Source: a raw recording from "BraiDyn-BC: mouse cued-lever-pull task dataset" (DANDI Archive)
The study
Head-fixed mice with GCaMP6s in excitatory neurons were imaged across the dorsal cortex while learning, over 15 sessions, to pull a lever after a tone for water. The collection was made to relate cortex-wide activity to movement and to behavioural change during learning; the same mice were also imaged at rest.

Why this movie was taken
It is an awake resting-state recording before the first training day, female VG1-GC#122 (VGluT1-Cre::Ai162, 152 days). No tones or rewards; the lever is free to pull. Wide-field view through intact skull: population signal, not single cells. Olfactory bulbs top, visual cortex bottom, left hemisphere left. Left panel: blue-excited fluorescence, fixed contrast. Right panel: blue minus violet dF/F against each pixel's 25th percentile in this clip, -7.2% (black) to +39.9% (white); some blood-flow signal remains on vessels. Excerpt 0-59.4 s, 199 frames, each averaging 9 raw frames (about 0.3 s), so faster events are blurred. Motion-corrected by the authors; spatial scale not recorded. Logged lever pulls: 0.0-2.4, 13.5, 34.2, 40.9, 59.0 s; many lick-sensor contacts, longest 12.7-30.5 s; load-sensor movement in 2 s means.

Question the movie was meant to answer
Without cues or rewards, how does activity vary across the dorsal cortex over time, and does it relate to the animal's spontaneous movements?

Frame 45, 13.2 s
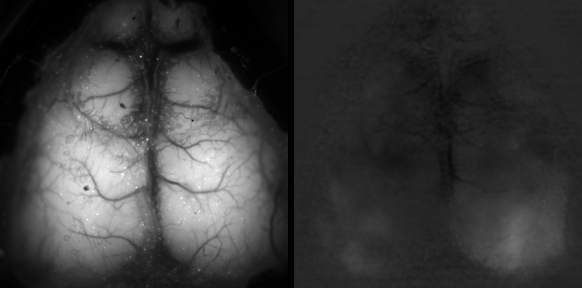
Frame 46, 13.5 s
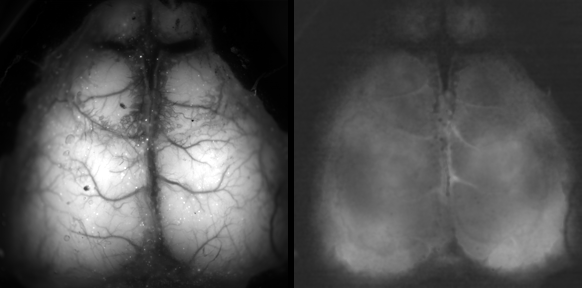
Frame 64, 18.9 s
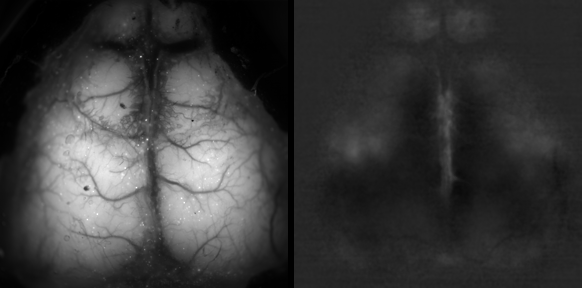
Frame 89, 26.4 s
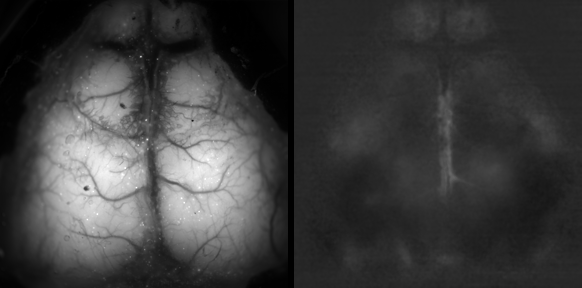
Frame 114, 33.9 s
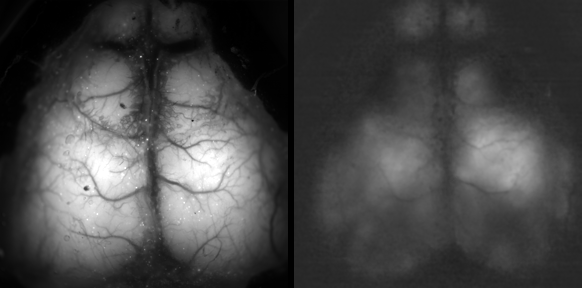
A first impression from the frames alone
Surges recur at a nearly constant spacing of about 2 to 2.7 s while their regional pattern changes. Seen: surge times in the notes and frames fall near 8.4, 10.8, 13.8, 15.6, 18.0, 20.1, 22.5, (24.6 faint), 27.3, 30.0 s, then 38.4, 40.5, 42.9, 45.3, 47.7, 50.7 s, and later 54.0, 56.7 and 59.4 s. Most gaps are 2.1-2.7 s, whether the surge is parietal, lateral-ring, frontal or visual, and with or without a pull. The rhythm is less clear at 31-36 s and 51-54 s. Inference: a slow common pacing signal (about 0.4 Hz, perhaps arousal, bouts of body or face movement, or an internal up/down cycle) may gate when the network activates, while local inputs decide where. The notes treat each surge as a separate event. Alternatives: peaks picked by eye, rhythmic movement, or breathing near the 0.3 s frame rate aliasing to a slow rhythm, although averaging should weaken that.

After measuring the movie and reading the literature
Cortical surges near spout contacts; weak rhythm
In one minute of rest in one mouse, activity over the cortex surged 25 times, often 2 to 2.7 seconds apart, but the beat does not pass strict tests; each of 13 new contacts with the lick spout had a surge beside it, while 12 of the surges had no such contact, so movement is a likely but unproven part of the cause.

The strict tests come first, because they went against the headline. Surge intervals are no more regular than surrogates with the same spectrum, a comb test gives p=0.06-0.17, and a 0.43 Hz bump reaches p=0.07 against second-order noise. None of five other movies shows the rhythm by the comb test. That test is weak for loose rhythms, and one minute cannot settle the matter.

What is seen is a resting cortex that surges 25 times in a minute, also in blue fluorescence alone. Half of the gaps (12 of 24) are 2.1-2.7 s, mostly in two stretches. Maps differ greatly, from visual at 18.0 s to a lateral belt at 27.3 s, with median correlation 0.17, yet cortical areas tend to peak together and the olfactory bulb does not. Shared timing with varying place is real.

The best clue comes from another sensor. All 13 of 13 new spout contacts have a surge beside them, where 7.8 are expected; tighter windows and other thresholds give 9-13 of 13, p<=0.010. Two-second load means follow the cortex mean, rho 0.74. But 12 of 25 surges have no new contact, and 11 of these lie inside an ongoing contact, where movement timing is unknown. The most regular run is among them. Across the dataset the alignment is clear in 3 of 6 movies and 2 of 4 mice. Nor does tempo simply copy behaviour: in three other movies movement onsets are 3.45 s apart (median) and surges 1.8-2.4 s.

I infer that movement bouts bring many surges with them. Cause is untested. Calcium rises 0.3-0.6 s before contact, so an internal cycle driving both remains possible, as does plain chance spacing.

Processing explains part. Averaged noise already gives gaps near 1.7 s, and 0.3 s frames make 2.1-2.7 s only three values. Our reconstructed violet signal has a bump of similar relative height but 4% of the power, dipping 0.9 s later, as blood flow would. Brain motion is small here.

The source paper reports no such intervals in the passages I read. The nearest opened paper, PMC10592480, already describes movement-linked, varied cortex-wide activity in awake mice. What remains is a modest case from one minute of one mouse.

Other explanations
(1) No special rhythm: smooth signal plus irregular events. About 0.30. For: IAAFT, comb and AR2 tests; 30 Hz noise averaged by 9 gives median gap 1.67 s, CV 0.47, 24% in 2.1-2.7 s, so part of the spacing comes free. Against: the clip has 50%, CV 0.37, and the 0.43 Hz bump in both halves.
(2) Internal pacer (arousal or up/down cycle) gating cortex and movement. About 0.12. For: rise before contact, surges without new contacts, shared timing with different maps. Against: weak autocorrelation, 0 of 5 repeats. No pupil or face data.
(3) Blood flow. About 0.04. Violet dF/F, reconstructed by us from the two panels, does have a 0.4 Hz bump of similar relative height (peak/neighbour 2.6 vs 3.2 corrected, 3.6 blue), which touches the reader's refutation criterion. But its absolute band power is 1.2 vs 31.4 and it dips 0.9 s after calcium (r -0.60), as a following blood response would; the +0.55 at -0.3 s means some contamination or incomplete subtraction is possible.
(4) Brain motion. <0.03 in the main clip: residual shift 0.05 px SD, correlation -0.14/-0.17 (high-passed -0.29/-0.13), one coherence bin 0.49. In other6 it is larger, 0.47 (high-passed 0.58), so motion or real movement is less separable there.
(5) Breathing aliasing. <0.03: averaging passes about 15% at 2.9 Hz (calculation); olfactory bulb does not join.
(6) Aberrant synchronous events known for some GCaMP lines could give flashes such as 56.7 s, not the series; authors report no such signs.

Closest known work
Nearest opened: PMC10592480 (passages): wide-field calcium in awake mice; locomotion, startle and twitches activate broad sensory and visual cortex, and varied patterns persist at rest. Same: varied cortex-wide patterns with movement. Differs: in passages read no 2-2.7 s spacing or spout-contact alignment; it stresses that resting fluctuations have random phase and need not match overt movement. What is left as new: only the 13-of-13 contact alignment and a weak 0.43 Hz bump in one minute of one mouse.
PMC8802326 (passages): review, fidgets and facial movement drive spontaneous signals; no such interval seen.
PMC10070758 (passages): awake rats, about 0.4 Hz prefrontal/hippocampal LFP cycles phase-locked to task events with varying length. Same time scale; differs in species, regions, method, task.
PMC5648115 (passages): GCaMP6 wide-field spectra and connectivity at 0.08-0.4 and 0.4-4 Hz, awake and anaesthetised; no interval analysis seen.
PMC10238096 (abstract only): cholinergic/noradrenergic axons coordinated over cortex with whisking and locomotion bouts.

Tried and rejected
Constant 2-2.7 s beat through the clip. Fraction of gaps in 2.1-2.7 s, p<0.001 AR1 and 0.002 AR2: dropped, since the window came from the same data. My earlier statement that tempo follows behaviour: withdrawn after comparing onset and surge gaps. Fixed-window contact-gap test p=0.007: replaced by freed window, p=0.026. Lever locking in the main clip: 3 usable events, p=0.38. Contact phase-lock to the filtered band, R 0.56, p=0.016: secondary; other2 p=0.18, other3 0.14, other4 0.91. Repeated frames: none (smallest difference 1.39); saturation 0.03%. Projection, averaging and excerpt: this is a surface view, so no depth projection; 9-frame averaging with peak picking yields spacings near 1.7 s from noise and blurs faster events; a 59.4 s excerpt holds only about 25 cycles, so chance regularity is plausible. The display subtraction does not create the surges (blue-only peaks).

